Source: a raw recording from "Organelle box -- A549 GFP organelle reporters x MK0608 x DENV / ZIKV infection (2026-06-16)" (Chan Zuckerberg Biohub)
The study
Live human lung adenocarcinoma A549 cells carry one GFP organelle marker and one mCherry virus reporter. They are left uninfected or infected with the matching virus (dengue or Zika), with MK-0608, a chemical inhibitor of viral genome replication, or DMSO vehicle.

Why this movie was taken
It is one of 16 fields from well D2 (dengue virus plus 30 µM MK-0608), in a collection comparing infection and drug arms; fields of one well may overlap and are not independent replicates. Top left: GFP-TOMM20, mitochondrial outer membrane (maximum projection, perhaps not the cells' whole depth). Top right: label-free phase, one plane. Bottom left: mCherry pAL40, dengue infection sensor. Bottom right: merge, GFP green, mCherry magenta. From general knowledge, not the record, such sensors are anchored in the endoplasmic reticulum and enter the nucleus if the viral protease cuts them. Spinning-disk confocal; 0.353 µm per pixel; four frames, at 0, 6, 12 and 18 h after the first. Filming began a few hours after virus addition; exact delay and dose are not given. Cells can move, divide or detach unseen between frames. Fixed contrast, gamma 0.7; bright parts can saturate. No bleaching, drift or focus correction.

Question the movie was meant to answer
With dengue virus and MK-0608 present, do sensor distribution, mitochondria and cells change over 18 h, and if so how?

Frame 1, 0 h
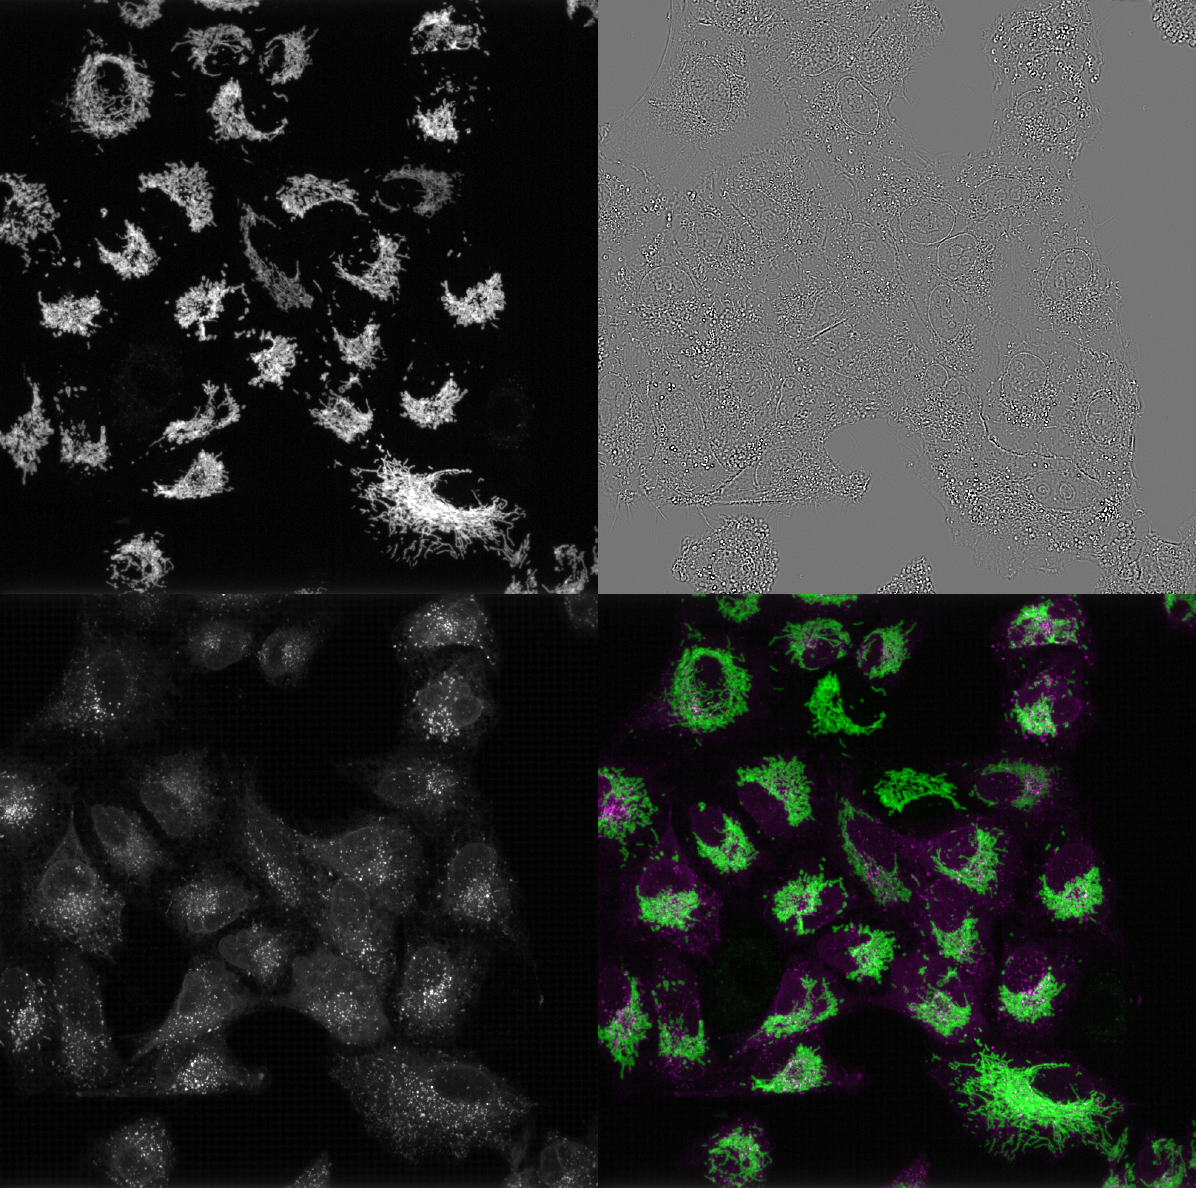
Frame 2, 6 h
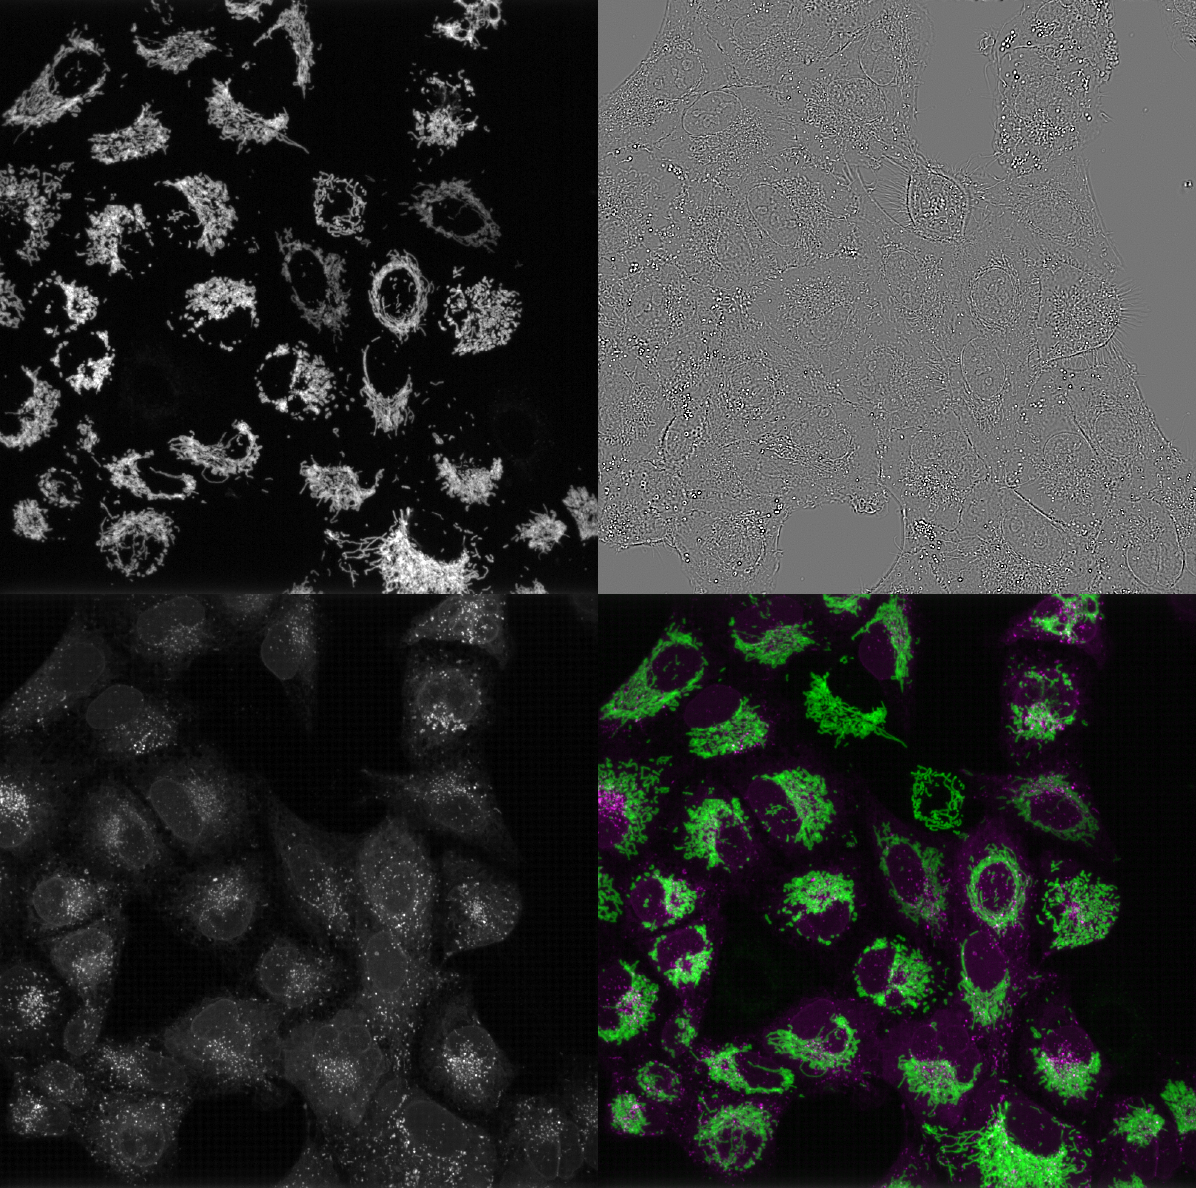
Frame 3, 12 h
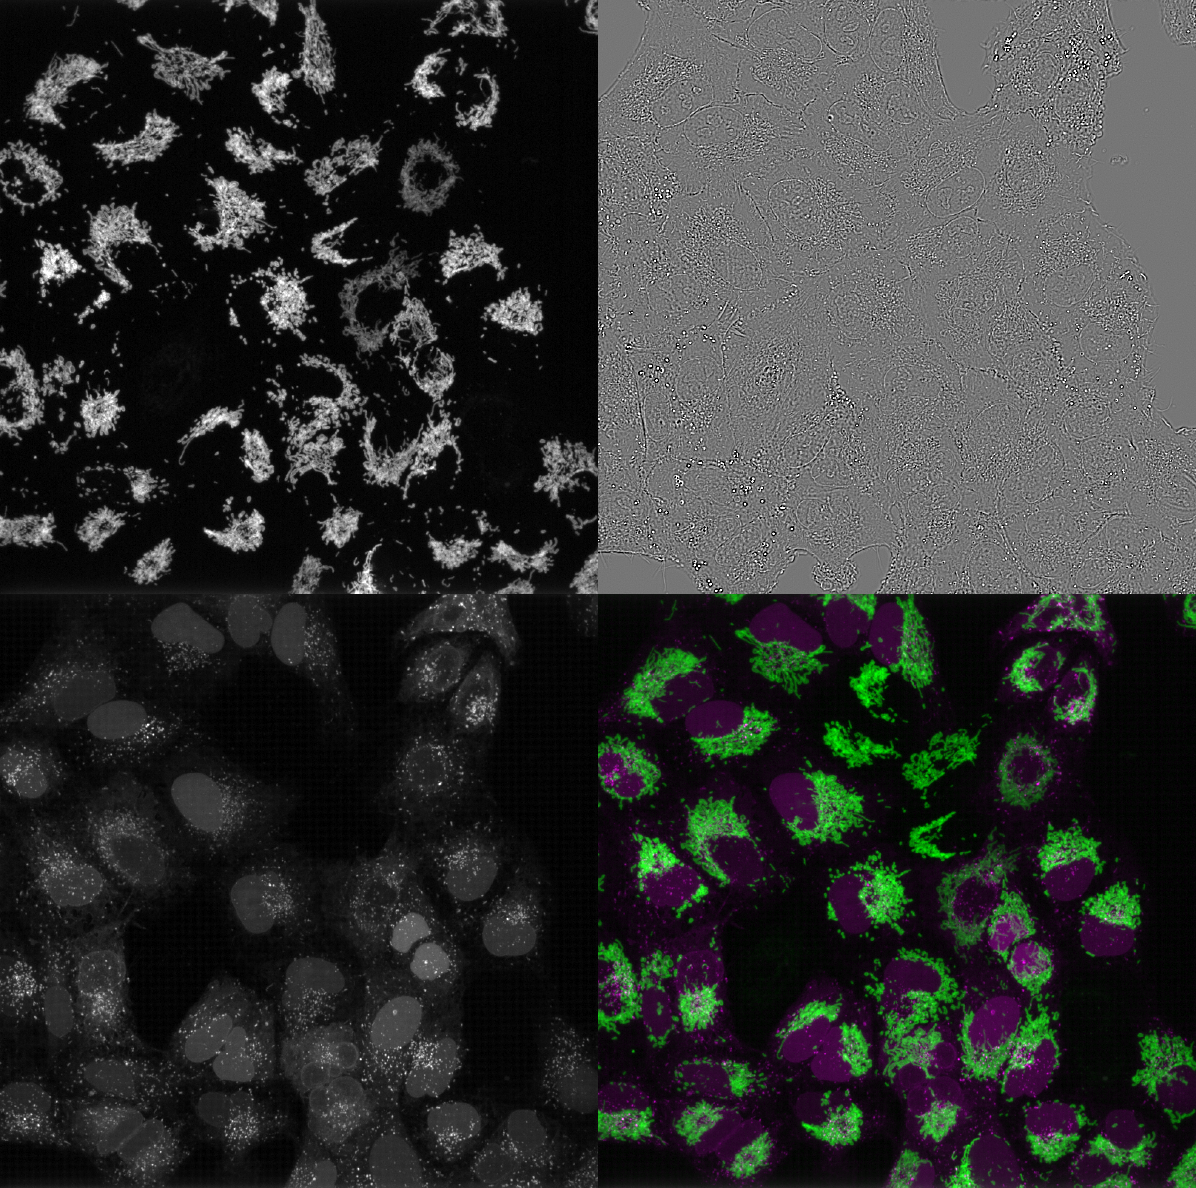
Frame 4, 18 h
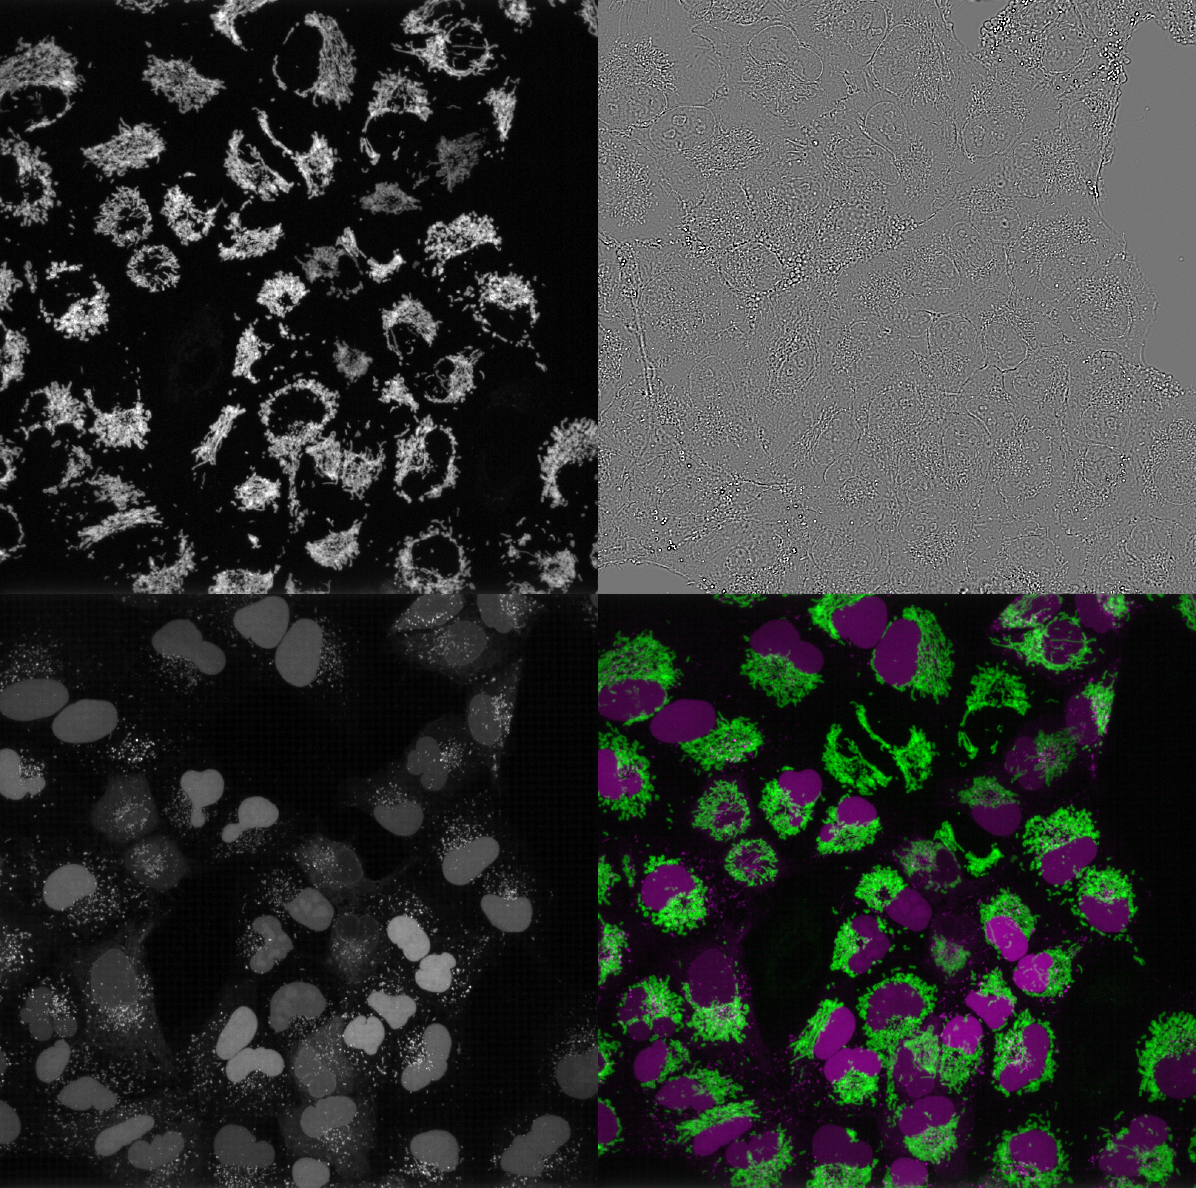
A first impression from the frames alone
Viral protease reporter turns on late but broadly despite the polymerase inhibitor. Seen: nuclei match cytoplasm at 0 and 6 h, many outshine it at 12 h and most at 18 h, while the cytoplasmic haze thins around many. From the notes: uninfected fields never do this, and a vehicle-treated infected field does it about 6 h earlier. Inference: MK-0608 delays NS2B-NS3 build-up rather than abolishing it. Slow activation of the nucleoside to its triphosphate, drug loss or incomplete inhibition would each allow delayed amplification. Alternatively, translation of incoming RNA could slowly fill nuclei with a stable product and no replication at all. The broad rise within one interval fits a first round of infection better than spread from a few cells.

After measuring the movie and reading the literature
Drug-treated dengue cells: sensor turns on late
In one well of dengue-infected human lung cells given a drug meant to block copying of the viral genome, the infection sensor still moved into the nuclei of most cells by 18 hours (62 of 99 in two fields, blind count), roughly 4 to 9 hours later than in one infected well without the drug; whether the drug caused the delay is untested.

The tests that would show cause are missing: there is one well per arm, and no viral RNA, viral protein, replication-dead genome or dose series. What follows is solid on what is seen and open on why.

The sensor should sit in the endoplasmic reticulum until the dengue protease frees it to enter the nucleus (general knowledge; the record only calls it an infection sensor). In the drug-treated infected field, sites chosen from the mitochondrial channel alone turn positive in 2/29, 2/38, 15/47 and 36/53 cases at 0, 6, 12 and 18 h. A second field of that well reaches 26/46. Uninfected fields at 18 h give 0/51 with vehicle and 8/60 with drug, so there is a false-positive background but no comparable change. Two vehicle-infected fields reach 50/62 and 43/53 already at 12 h. By hand the main field's median ratio climbs from 0.66 to 5.99 and the cytoplasmic haze falls from 79 to 28, but hand-picking probably favoured bright nuclei: its 39/42 positives become 36/53 when blind.

The first reader's observation therefore stands, with corrections. Nuclei start below, not level with, cytoplasm. 'Many' at 12 h is about a third blind, and the blind nuclear level itself had not yet risen. The turn-on spreads over two intervals. The lag is about 4-5 h at 12 h and 7-9 h at 18 h, so a slower rise fits as well as a fixed six-hour shift. Saturation is negligible; projection can blur nucleus and cytoplasm together but cannot make nuclei several-fold brighter; clipping exaggerates the largest ratios.

Why late? The ordinary reading is that MK-0608 slows genome amplification without stopping it; 5-15 µM reported EC50 values for the compound make breakthrough at 30 µM plausible. I give this 0.5. The curve shape does not support it over translation of incoming genomes alone, which would fill nuclei quadratically and fits well; published polymerase-dead RNA gives little lasting signal, so I give that 0.25. A plain difference between wells gets 0.2.

Nearest in print is FlavER (PMC9640912), where dengue moves such a sensor from about 8 h; a protease sensor lowered by a related nucleoside is also published, as an endpoint (PMC5697845). What is left as new is a late live turn-on under MK-0608 in one well: an expected result of partial suppression, useful mostly as a caution that a positive sensor does not by itself show replication.

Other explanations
1. Translation of incoming genomes only, filling nuclei with a stable product. For: quadratic fit above, and the sensor integrates. Against: polymerase-dead dengue RNA is translated at 4 h but gives very little later signal (PMC9933715), though luciferase integrates less; the response is strong and widespread. Test needed: replication-dead genome; not possible here. Probability 0.25.
2. Difference between wells in virus dose, plating or timing. For: one well per arm. Against, weakly: 0 h positives match (4/57 in D2, 3/86 in C2), and C_2_10 has cell cover close to D_2_7 (0.59 versus 0.54) yet is still early. Matching starting ratios do not show matching dose. Probability 0.2.
3. Imaging or processing artefact. Against: same contrast in all movies, negligible saturation, absent in uninfected fields. The record calls the GFP a maximum projection but does not state the mCherry projection. Projection adds cytoplasm above and below to the nucleus, so it can pull N/C towards one but not several-fold above it; clipping inflates ratio size but not its direction; four frames limit timing only. Probability under 0.02.
4. Drug toxicity or leaky nuclear envelopes. Against: uninfected drug field stays at median 1.28 (1.24 at 0 h); leakage would equalise compartments. Its 8/60 positives leave a small drug or crowding effect open. Probability 0.03.
Slow nucleoside activation, drug loss or too little drug are sub-cases of the main explanation, not separable here.
First round versus spread: not decided. Positives spread over two intervals (2/38, 15/47, 36/53), not one.

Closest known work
Nearest, PMC9640912 (opened): FlavER, an ER-anchored, protease-released nuclear sensor in U2OS cells. Same: DENV drives the sensor into nuclei from about 8 h, half-maximum about 14 h, mock cells do not (text; caption of Fig. 7). Differs: cell line; no polymerase inhibitor found in the passages read. Its nuclear rise was described as linear.
PMC5697845 (opened): DENV protease sensor cells with the related nucleoside 2-CM; signal fell in agreement with virus yield. Differs: endpoint readout, no live delay.
PMC4862633 (opened): 7DMA against Zika in Vero; potency lost when added after about 10 h, near onset of RNA production; incomplete antigen block at lower dose. Differs: Zika, no sensor, no live cells.
PMC9933715 (opened): polymerase-dead DENV RNA translated at 4 h, very little signal after; NITD008 almost abolishes replication. Differs: transfected RNA, luciferase.
PMC12057363 (opened for terms only) and PMC11271582 (opened for terms only): other inhibitors; nothing on this delay in the passages read.
Left as new: a live protease sensor turning on late, in most cells, with MK-0608 present, in one well.

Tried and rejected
Automatic plateau segmentation found similar numbers of objects in uninfected fields; counts discarded. Field-wide ratio drifts upward in the uninfected drug field, so its 12 h lag was dropped. Acceleration as evidence for replication was dropped after the shape fit: both mechanisms fit. Cross-correlation for overlap gave 0.14 and 0.11, but successive frames of one field gave only 0.17, so overlap of fields is not excluded. view_frames refused other4; it was viewed and measured by script but not counted. Five movies opened, the limit; D_2_12, A_2_6 and B_2_1 were not. Single cells were not tracked across 6 h gaps.

